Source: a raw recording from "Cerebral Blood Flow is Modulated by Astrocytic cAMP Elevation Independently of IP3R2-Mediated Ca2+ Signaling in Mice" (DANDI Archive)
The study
Astrocytes wrap the brain's blood vessels. The authors ask whether raising astrocyte cAMP changes vessel diameter, and whether this needs calcium release through IP3R2. In the bPAC mice, astrocytes carry a bacterial enzyme that makes cAMP under blue light.

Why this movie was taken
It is one of several recordings from the control group compared with the bPAC mice; the record does not say exactly what controls express in place of bPAC. The mouse is an awake 11-week-old male (C57BL/6j). Somatosensory cortex is seen from above with a one-photon macroscope. Astrocytes carry Pink Flamindo, which brightens as cAMP rises; vessels are dark and single cells are not resolved. Left: fluorescence, fixed contrast, gamma 0.7. Right: smoothed brightness change from the first 18 s (mid-grey none, white brighter, black dimmer; range -12% to +12%). Blue light is on from 18.9 to 19.9 s; an even flash then is light leaking into the camera. The 150 frames run from 0 to 119.2 s, 0.8 s apart, each averaging 4 raw frames; this is an excerpt (raw frames 231-830 of 1600), downsized. Motion and bleaching are uncorrected; these and blood volume also change brightness. Scale not recorded; the view may be rotated or mirrored.

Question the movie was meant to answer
Does the astrocyte cAMP signal change after a blue-light pulse in a control mouse, and if so when and where?

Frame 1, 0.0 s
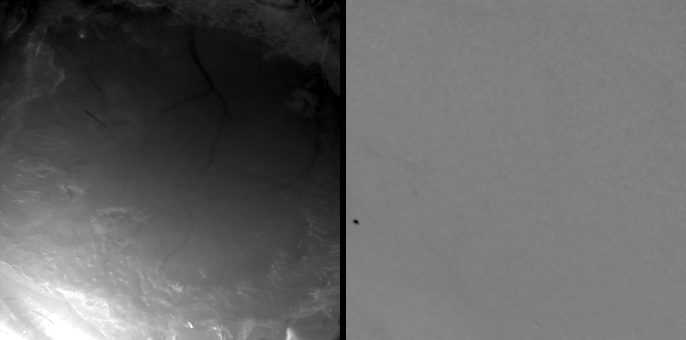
Astrocytes tile this patch of somatosensory cortex and press their endfeet against its blood vessels, so their internal signals are well placed to influence vessel tone. Their cAMP is set by adenylyl cyclases, which make it, and phosphodiesterases, which break it down. In other work, noradrenaline raised cortical astrocyte cAMP through beta-adrenergic receptors, but only when its release was sustained: 10 s air-puff startles gave no significant Pink Flamindo rise (PMC6981284). Brief arousal in an awake mouse is therefore a weak source of cAMP change. Pink Flamindo brightens when it binds cAMP, and here it reports the pooled level of many astrocytes rather than that of single cells. Surface vessels stand out as a dark branching tree because blood absorbs light; I cannot tell arteries from veins here.

The coming blue pulse would drive cAMP synthesis in bPAC astrocytes. In this control it tests whether light alone, or something it provokes such as heating or arousal, moves the signal.

For now the astrocyte population is at rest: the change map is almost evenly grey, including over the vessel tree, with no local patch of raised or lowered cAMP. Because the map is measured against these first 18 s, that shows a steady signal, not a low cAMP level. The strong brightness toward one edge probably comes from bone or window margin, and should not be read as higher cAMP.

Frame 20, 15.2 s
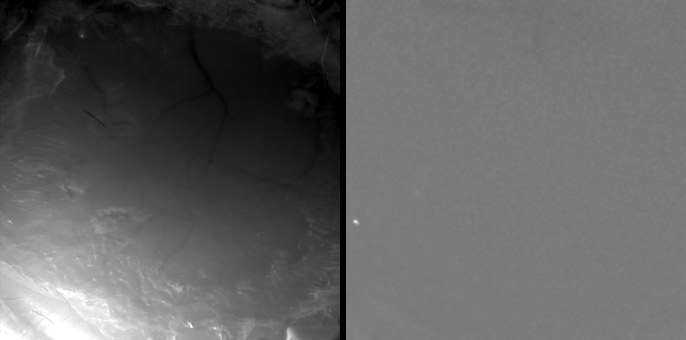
The astrocytes show no lasting or local cAMP change before the pulse, but the signal they report through is not flat. Across the parenchyma it rises by up to about 1% at 2.4 to 3.2 s, sits roughly 0.5% low from 4.8 to 8.0 s, rises by a similar amount at 10.4 s and is up to 0.8% low from 13.6 to 15.2 s. The last fall takes only about 2 s and the earlier dip recovered, so bleaching does not explain it.

The main vessel trunk becomes slightly lighter and darker than its surroundings in step with these swings, and the first comes without detectable tissue movement. Slow vasomotion, seen in other awake mice at 0.05 to 0.25 Hz (PMC12361817), would change blood absorption in this way, and blood absorption is known to contaminate widefield fluorescence (PMC12119086). It is the likelier source, though brightness alone cannot exclude cAMP and two swings do not establish a rhythm.

The 10.4 s event has something more. Surface structures gain relief-like edges and the dark margin beyond the cortex rises by nearly 3%, so the mouse probably moved. Any response to blue light must outlast or exceed these fluctuations.

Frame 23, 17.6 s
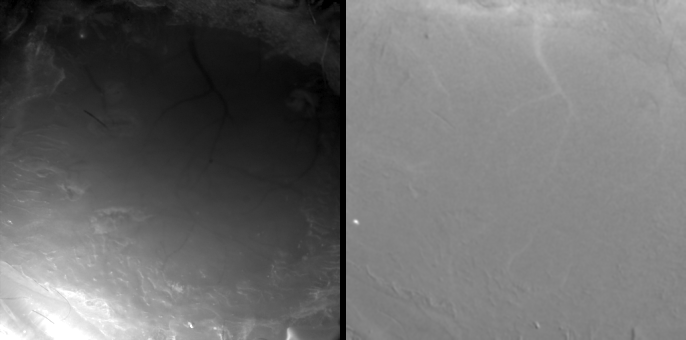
The astrocytes give no convincing sign of a cAMP rise here, although the whole field brightens before the blue pulse is due. The parenchyma near the trunk climbs from about 0.7% below baseline at 16.0 s to about 2% above it at 17.6 s, while the middle of the cortex gains only about 1%. Blue light starts at 18.9 s, so by the stated timing this is not a response to it.

The pattern also argues against cAMP. The margin beyond the cortex rises most, by over 4%, although it is not darker than the parenchyma beside it. The extra light there is about three times that over the central cortex, where the absolute gain is nearly the same in dim and bright tissue. A change in sensor brightness should scale with fluorescence; light or haze added from the margin side fits better. Relief-like edges suggest the mouse moved, as at 10.4 s.

The vessel trunk gains about 1% more than its flanks. It lightens as one broad band across its width, while the tissue is displaced by only about 2% of that width, so a sideways shift is a poor explanation. Less blood absorption or a focus change could do it; the trunk does not measurably narrow.

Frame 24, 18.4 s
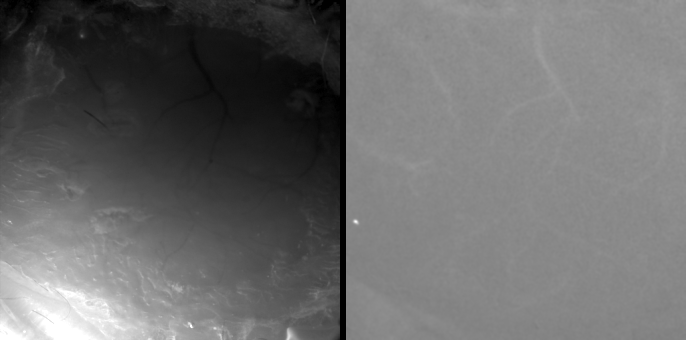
The astrocytes still show no cAMP rise of their own just before the blue pulse, but the signal has not returned to baseline. Near the trunk the parenchyma falls from about 2% to 1.4% above it, and the margin from over 4% to under 2%, while the middle of the cortex stays about 1% high. The remaining excess is nearly the same absolute amount of light across most of the cortex, so it still looks added rather than proportional to sensor fluorescence. The relief-like edges have largely gone, so the tissue has probably settled after a brief movement. No even flash has appeared yet.

The vessels subside along with the parenchyma. The trunk's excess over its flanks falls from about 1% to 0.7%. The side branch, the curved vessel and finer branches keep excesses of about 0.2 to 0.4%, easier to see now that the margin's extra light has faded. Vessels lighter than their surroundings without tissue movement point to slightly less blood absorption, from reduced volume or changed oxygenation. A residual focus change remains possible, and I see no narrowing. The pulse will thus begin from a baseline about 1% high.

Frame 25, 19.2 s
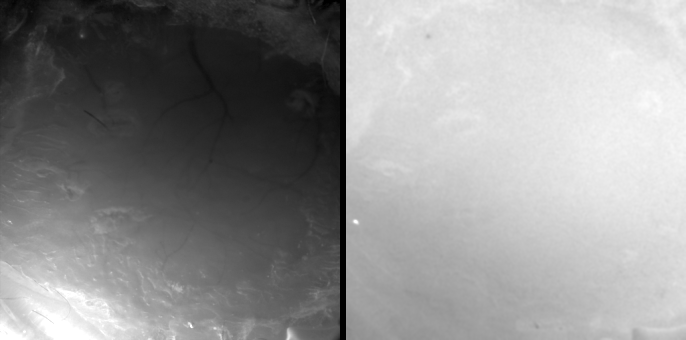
The astrocytes cannot be read for cAMP here, because blue light is on and its leak into the camera dominates the signal. Within one 0.8 s step the dim cortex jumps by about 8 to 10%, and the dim margin and surface patches beyond the parenchyma rise too. Speed alone would not rule out cAMP: in a bPAC mouse of the same study the signal was already about 14% up in the first view after its pulse. A rise this even, including outside the cortex, fits leak, but a smaller true rise could be hidden underneath. The bright edge gains only a few percent mainly because it starts brighter; the leaked light itself is spread fairly evenly.

The vessel tree has almost vanished from the map but stays dark in the fluorescence view, so vessels gain about the same fraction as the parenchyma. The leaked light is probably filtered by blood too, perhaps as reflected light or blue-excited tissue fluorescence. This bears on the lightening of the vessels just before: the flash adds about four times as much light around the trunk as at 17.6 s, yet barely lifts the trunk above its flanks. Added light of this kind therefore does not pick out vessels. No change in vessel calibre is visible. The informative test is what remains once the light is off.

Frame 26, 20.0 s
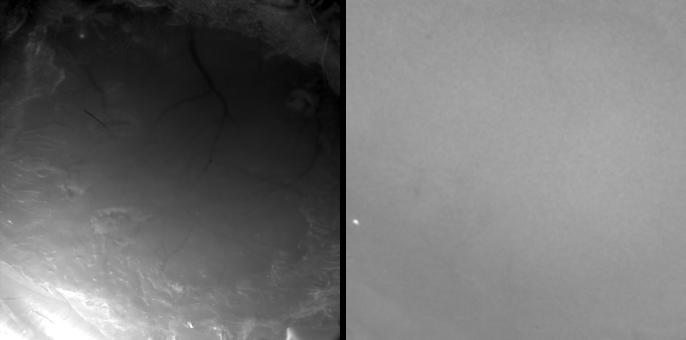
The astrocytes show no clear cAMP response as the blue pulse ends; most of the signal disappears with the light. The flash collapses within one 0.8 s step, from most of the way up the scale to a few percent above baseline. That is faster than I would expect phosphodiesterases to clear cAMP through a whole population, which supports light leak as its cause.

The small remainder is probably the tail of the pulse. Each view pools four raw frames, and if this one is centred on 20.0 s, its first part still falls before light-off at 19.9 s. The remainder is smooth and roughly follows the flash's gradient, weakest toward the already bright edge, with no focus on the vessels. A small true cAMP rise or the earlier field-wide brightness fluctuation could contribute; views fully after the pulse must separate these. The vessel tree barely shows in the map, and I see no change in calibre.

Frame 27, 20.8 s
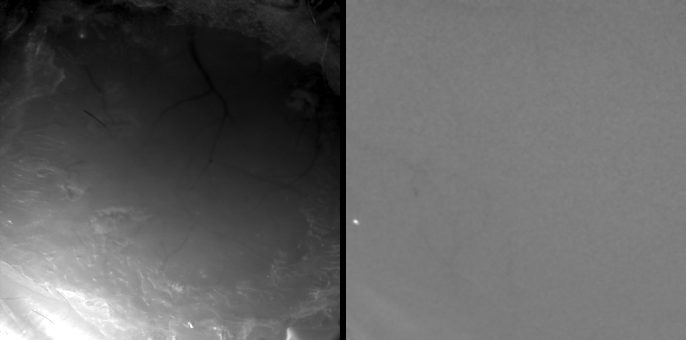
The astrocytes carry no detectable cAMP rise out of the blue pulse: in the first view fully after light-off, Pink Flamindo is back at its pre-pulse level across the cortex. The few-percent excess at 20.0 s has gone within one 0.8 s step and has taken its gradient across the window with it. This supports reading that remainder as the tail of the pulse rather than cAMP, which would be expected to linger until phosphodiesterases cleared it.

The vessel trunk, slightly lighter than its surroundings at 18.4 s, now nearly matches the parenchyma in the map, so that pre-pulse change was also transient. I see no change in calibre. Faint dark traces over a few fine surface structures are small enough to be a slight tissue shift or blood change.

This excludes only a large, immediate response. A slower rise, for example through arousal and noradrenaline, could still develop over the coming seconds.

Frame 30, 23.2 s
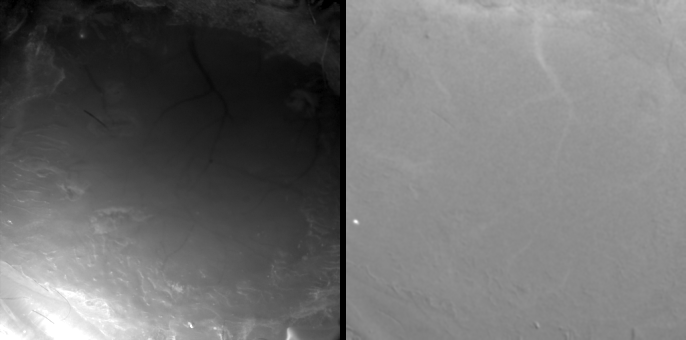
The astrocytes may look as if they respond about 3 s after the pulse, but this brightening is not convincing evidence of rising cAMP. Pink Flamindo stays flat through 21.6 s, then the whole field gains at 22.4 s and more at 23.2 s, reaching about 2.6% near the trunk and 1.4% in the middle of the cortex. The gain is again largest in the dark margin, over 4%, as in the fluctuation at 17.6 s, before any blue light.

Relief-like edges across surface structures appear with the onset at 22.4 s, so the mouse probably moved. The trunk lightens first near the margin, and its branches stand out only by 23.2 s, as the edges soften; the trunk then exceeds its flanks by about 1%. The much brighter blue flash did not lift the trunk like this, so added light alone is a poor explanation. Reduced blood absorption fits better, though a focus change could mimic it, and I see no narrowing. Arousal-driven cAMP could lie beneath this, but bouts this brief rarely raise it in other work (PMC6981284), and only a parenchymal rise that persists after the movement would support it.

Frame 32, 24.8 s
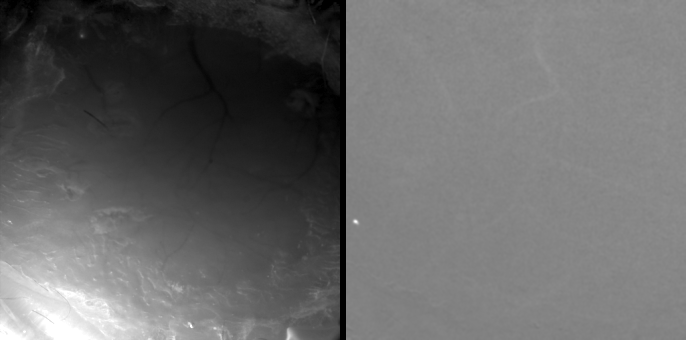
The astrocytes are losing the brightening that followed the pulse, which argues against a lasting cAMP rise, but the signal is not yet back to baseline. The parenchyma falls from 2.6% near the trunk at 23.2 s to 1.6% at 24.0 s and 0.9% at 24.8 s, with about 0.6% left in the middle of the cortex. The dark margin drops from over 4% to under 1% in the same time. The relief-like edges have already faded by 24.0 s, so the tissue has settled before the light has. At 24.0 s the remaining excess is nearly the same absolute amount in dim and bright tissue, which again looks added rather than proportional to sensor fluorescence.

The trunk recovers at about the parenchyma's pace, its excess over the flanks going from 1.0 to 0.5%. The vessels differ among themselves, though. The trunk's continuation beyond the fork has nearly merged with the parenchyma by 24.8 s, the side branch is still distinct, and a thin vessel running obliquely below the fork is only now faintly lighter. With the tissue still, less blood or altered oxygenation in particular vessels becomes more likely; a small change of focus could still contribute, and I see no narrowing.

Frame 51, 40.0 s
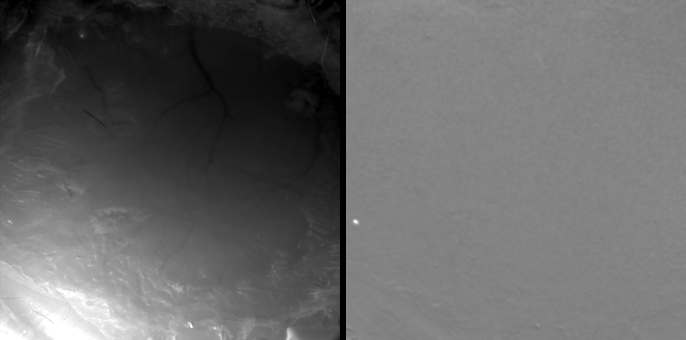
The astrocytes still show no lasting cAMP response: Pink Flamindo reaches its pre-pulse level by 25.6 s, dips very slightly at 27.2 s, and is within 0.5% of that level at 40.0 s, about 20 s after light-off. In between comes a longer surge, from 28.0 to about 33.6 s, peaking near 2.5% beside the trunk and about 1% in the middle of the cortex. Relief-like edges, strongest at 30.4 s, and a margin gain of up to 5% repeat the earlier pattern, so this is probably another movement bout rather than a delayed light effect. A smaller lift of just under 1% at 39.2 s comes without movement and resembles the slow swings before the pulse.

The vessels again behave unequally. The trunk is lightest at 31.2 s, about 1.7% above its flanks. Its continuation beyond the fork merges with the parenchyma first, by 33.6 s, while the trunk, the side branch and the oblique vessel still keep a trace. The oblique vessel had also held its trace to 26.4 s, after the trunk lost its own. This favours changes in blood volume or oxygenation that differ between vessels, though focus could contribute. Only a faint trace remains on the upper trunk at 40.0 s, and the trunk does not measurably narrow.

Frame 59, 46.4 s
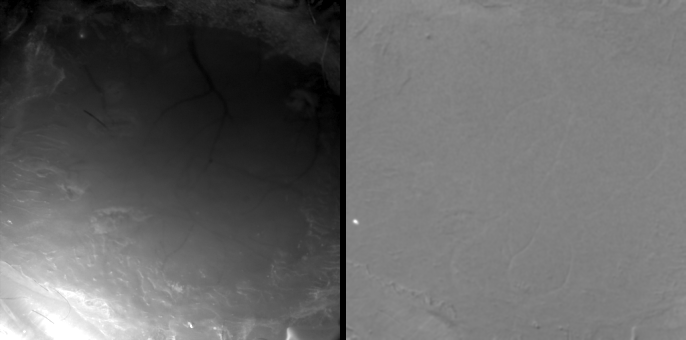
The astrocytes remain without a detectable cAMP response about 26 s after light-off. Pink Flamindo falls about half a percent between 40.0 and 41.6 s and then stays 0.2 to 0.4% below its pre-pulse level until 45.6 s. That is shallower than the dips before the pulse, so it looks like another slow fluctuation. It lightens only marginally at 46.4 s.

What changes at 46.4 s is the position of the tissue. Relief-like edges return on surface structures, and the trunk beyond the fork, the curved vessel and several finer vessels toward the brighter part of the cortex appear as thin lines. The clearest fine vessel is light on one side and dark on the other, as a narrow dark vessel looks when it moves sideways. The displacement runs opposite to that of the earlier bouts and is about 2% of the trunk's width, so the mouse is probably beginning a different movement. These lines are therefore poor evidence for less blood in small vessels. The upper trunk hardly changes, and I see no measurable narrowing.

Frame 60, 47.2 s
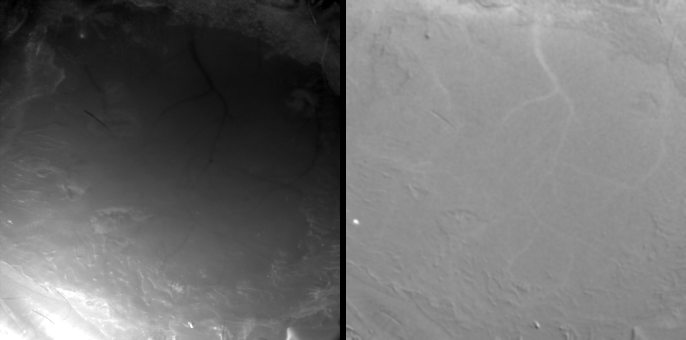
The astrocytes still give no convincing cAMP response, although the whole field brightens about 27 s after light-off. Pink Flamindo in the parenchyma goes from near baseline to about 2.6% above it beside the trunk, and 1.4% in the middle of the cortex, within one 0.8 s step. The gain is largest in the dark margin, nearly 5%, which resembles the fluctuation before the pulse. Relief-like edges strengthen and the tissue has swung back to the usual side, so the mouse is probably in another bout of movement, with added light contributing most to the field-wide gain. Arousal-driven cAMP could accompany it, but would have to outlast it to be recognised.

The vessels now lighten in earnest. The upper trunk, barely visible at 46.4 s, exceeds its flanks by about 1.3%, the side branch by about 0.6%, and the trunk beyond the fork, the curved vessel and fine vessels by about 0.4%. The fine vessels have become single light lines instead of light and dark pairs, so this is more than the displacement of the previous view. Reduced blood absorption throughout the tree is possible; defocus could also lighten thin vessels. The trunk lightens across its width, with no measurable narrowing.

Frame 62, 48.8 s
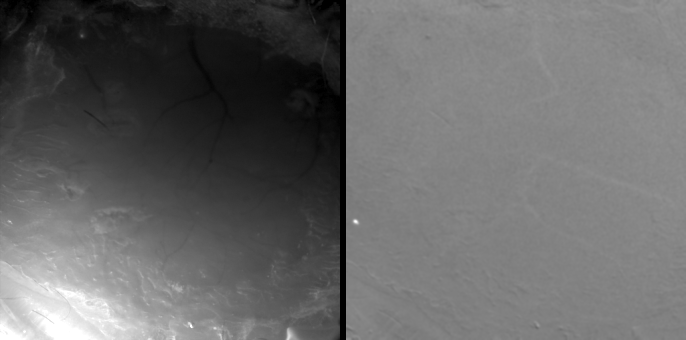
The astrocytes are not retaining the latest brightening, which again argues against a cAMP rise. The parenchyma beside the trunk climbs further to about 3% at 48.0 s, then falls to under 1% at 48.8 s, about 29 s after light-off, with about 0.4% left in the middle of the cortex. The dark margin loses most of its excess in the same step and most relief-like edges fade, which fits tissue settling after movement better than phosphodiesterases clearing cAMP across the cortex.

The vessels part ways as the field settles. The upper trunk's excess falls from about 1.3 to 0.4%, while the trunk beyond the fork and the curved vessel merge with the parenchyma. The oblique vessel, running toward the side of the window, instead becomes slightly lighter as the trunk fades, to about 0.4%. The same late behaviour followed the bouts near 23 and 31 s, so it is unlikely to be chance. Uniform haze would not leave such a selective trace; a vessel whose blood volume or oxygenation recovers more slowly than the trunk's would. Whether that makes it a vein cannot be told here, and I see no narrowing.

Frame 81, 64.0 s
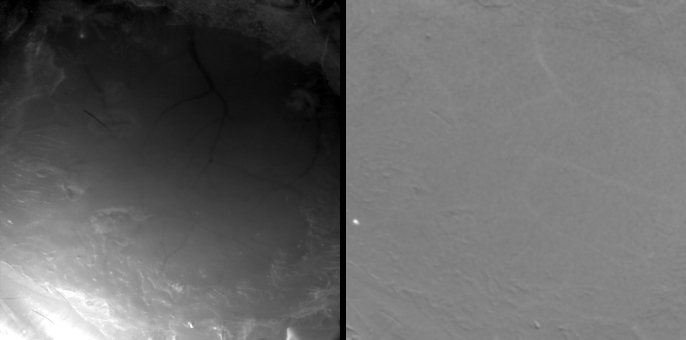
The astrocytes still show no lasting cAMP response about 44 s after light-off. Pink Flamindo is at its pre-pulse level by 49.6 s, stays within half a percent of it to 60.8 s, then surges to about 2% beside the trunk at 62.4 s, with about 1% in the middle of the cortex, and is almost back by 64.0 s. The dark margin gains nearly 5% and relief-like edges peak in the same view, so this looks like another movement bout, unrelated in timing to the pulse.

The vessels repeat their earlier sequence. At 61.6 s the upper trunk lightens first; by 62.4 s the side branch, the curved vessel, the trunk beyond the fork and the fine vessels have joined it. As the parenchyma settles at 64.0 s, the trunk beyond the fork and the fine vessels have already merged with it, the trunk and side branch are fading, and the oblique vessel is as light as at any point in the bout. This recurrence favours a brief drop in blood absorption that different vessels recover from at different rates, perhaps involving vasomotor tone. A repeatable focus change could mimic part of it, and the trunk does not measurably narrow.

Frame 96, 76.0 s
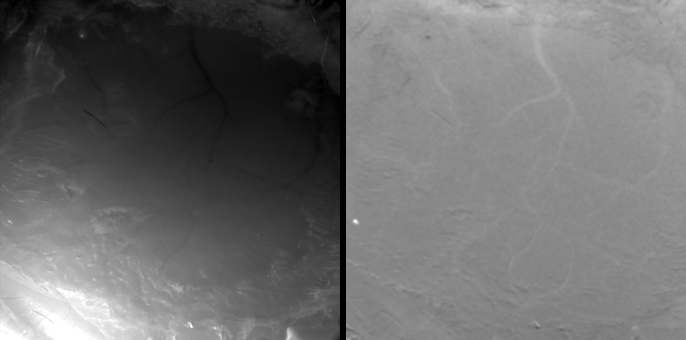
The astrocytes still give no convincing cAMP response, although about 56 s after light-off the field brightens again. Before this, Pink Flamindo sits at or below its pre-pulse level, by up to 1%, apart from a lift to about 0.5% at 68.8 s. That lift is nearly the same fraction across the cortex, comes without renewed movement and carries the trunk with it, so a slow change in blood absorption is plausible. The surge begins at 75.2 s and by 76.0 s reaches about 2% beside the trunk and 1% in the middle of the cortex. The dark margin gains about 4%, which again points to added light with movement.

The trunk, its branches, the curved vessel and fine vessels in the brighter cortex all lighten together at 76.0 s, the trunk by about 1.1% over its flanks. This is much as in the earlier bouts and the blue flash did not do it, so reduced blood absorption is a fair reading, perhaps from arousal-related constriction. The fine vessels are less secure: the tissue was pushed the opposite way at 75.2 s, and the clearest fine vessel still lightens mainly along one side. Defocus remains possible and I see no measurable narrowing.

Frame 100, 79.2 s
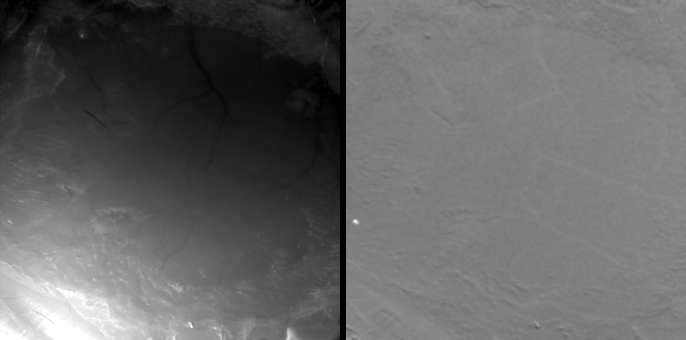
The astrocytes do not keep the surge as a cAMP rise. Pink Flamindo peaks at 76.8 s, about 3% beside the trunk and 1.3% in the middle of the cortex, eases at 77.6 s, and is at baseline in the middle of the cortex at 78.4 s and beside the trunk by 79.2 s, some 59 s after light-off. The dark margin peaks at over 7% and falls with it, and relief-like edges are strongest at 76.8 s, so movement with added light again explains most of the field-wide change.

The vessels change in sequence. The trunk is lightest at 76.8 s, about 1.5% above its flanks. Its continuation beyond the fork fades by 78.4 s, and the fine vessels follow. The oblique vessel peaks a step later, at 77.6 s, at about 0.6%, and still holds about 0.4% at 79.2 s. The same order followed the bouts near 23, 31, 48 and 62 s, which favours real blood changes with different timing. In other work arterioles generally react faster than veins, so the late vessel may be a vein, but early blood loss from large veins at movement onset is also known (PMC11931294), so the fast trunk need not be an artery. I see no measurable narrowing.

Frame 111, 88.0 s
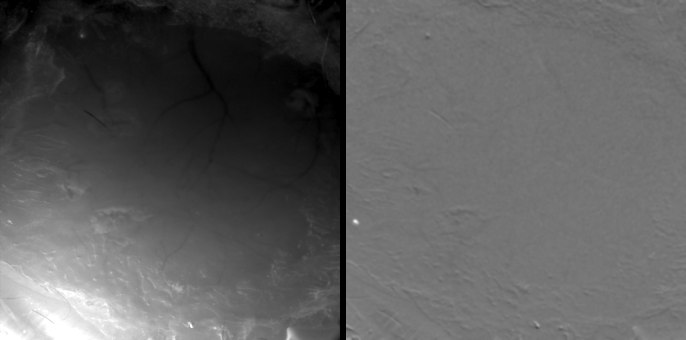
The astrocytes again show no lasting cAMP rise, some 68 s after light-off. Pink Flamindo sits about 1% below its pre-pulse level from 80.8 to 83.2 s, rises from 84.0 s to a peak of about 1.4% beside the trunk at 85.6 s, and is about 1% low again at 88.0 s. The dark margin gains about 3% and the tissue is displaced as before, so this is probably another movement bout. The dips after bouts suggest more blood absorption as well as slow bleaching.

The upper trunk turns slightly darker than the parenchyma from 80.8 to 82.4 s, by about 0.3%. That is no larger than its dips before the pulse, and it is partly one-sided, as a small tissue shift would make it. Refilling with blood is possible, but I see no widening. The oblique vessel holds its light trace at 80.0 to 80.8 s, after the trunk has lost its own, and loses it by 83.2 s. At 84.8 s it looks dark only along one edge and light along the other, which is displacement rather than more blood. It gains little in this smaller bout, while the trunk lightens by about 1%.

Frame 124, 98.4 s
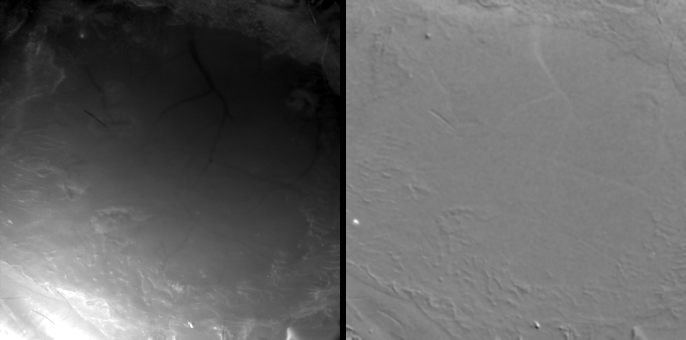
The astrocytes still show no convincing cAMP response, even as the field brightens again about 78 s after light-off. Pink Flamindo stays about 1 to 1.5% below its pre-pulse level for most of this time, apart from a partial recovery at 91.2 s. At 98.4 s it jumps back to about its pre-pulse level. The dark margin gains more and relief-like edges strengthen, so another movement bout is likely. Only persistence would suggest cAMP.

The trunk lightens by about 0.5% at 91.2 s and 0.7% at 98.4 s, the second time with its side branch. The thin dark line it carries from 92.8 to 96.8 s lies along one side, with a paler opposite side. That is what the slow drift of the tissue, by now about 4% of the trunk's width since the start, would produce, so it is not evidence of refilling. The oblique vessel's dark edge near 91.2 s is paired with a light one for the same reason. At 98.4 s it lightens as a single line along with the trunk, and one view cannot show whether it again fades later. I see no narrowing.

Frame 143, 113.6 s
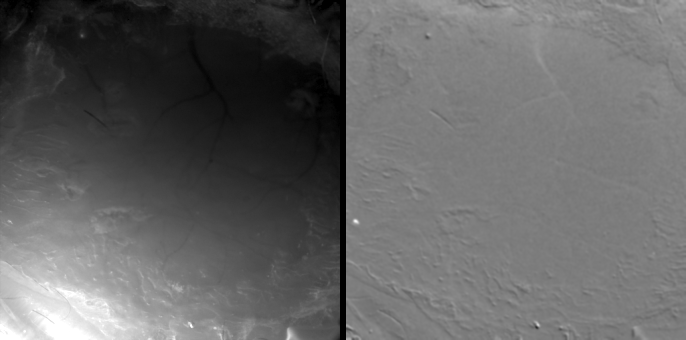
The astrocytes still show no sustained cAMP rise, up to about 94 s after light-off. Pink Flamindo stays within about half a percent of its pre-pulse level until 110.4 s, dips to about 1% below it at 112.0 s, and partly recovers at 113.6 s. The dark margin flickers up at 100.8, 103.2, 107.2 and 113.6 s, each time with a small displacement of the tissue, so the mouse is probably making a run of brief movements.

The vessels hold their change longer than after single bouts. The trunk stays roughly 0.3 to 0.8% lighter than its flanks until 110.4 s, loses nearly all of this at 112.0 to 112.8 s as the field dips, and lightens again at 113.6 s. The side branch follows it. The oblique vessel stays about 0.2 to 0.4% lighter throughout, including when the trunk's trace has gone, as it did more briefly after earlier bouts. Haze cannot leave that selective trace; less blood or altered oxygenation, renewed by each movement and slower to recover there, could. Surface relief also persists, but it grows slowly and steadily through the recording, so it reflects tissue drift more than any single bout. I see no narrowing.

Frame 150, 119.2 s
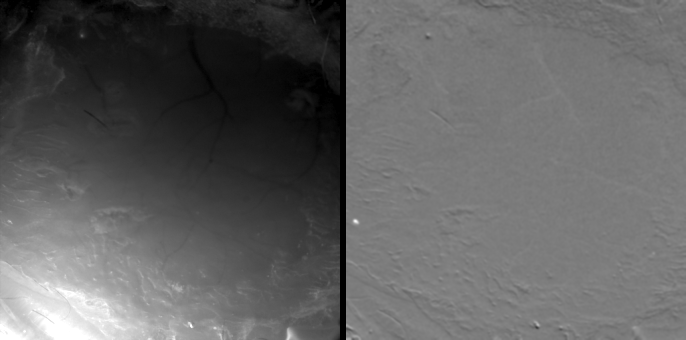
The astrocytes end the excerpt, about 99 s after light-off, without a lasting cAMP rise. The dark margin loses its excess at 114.4 s, and a smaller margin lift with movement follows at 116.0 s. Pink Flamindo stays within half a percent of its pre-pulse level to 117.6 s, dips to about 1% below it at 118.4 s and ends about half a percent low. The quietest moments have sunk by well under 1% since the start, which fits slow bleaching or blood changes at least as well as falling cAMP; the same mouse recorded under anaesthesia drifts down by about 1% too.

The vessels keep small, unequal changes. The trunk's trace fluctuates between about 0.4 and 0.7%, vanishes at 118.4 s and partly returns at the end. The oblique vessel stays about 0.3% lighter even when the field is darkest and the trunk's trace is gone, which haze cannot explain. Slower recovery of its blood volume or oxygenation could; no narrowing is visible.

Over the whole movie, only the flash is locked to the pulse. Blue light therefore produced no detectable sustained astrocyte cAMP response in this control, although a change of about 1% or a brief one could be hidden beneath the fluctuations.

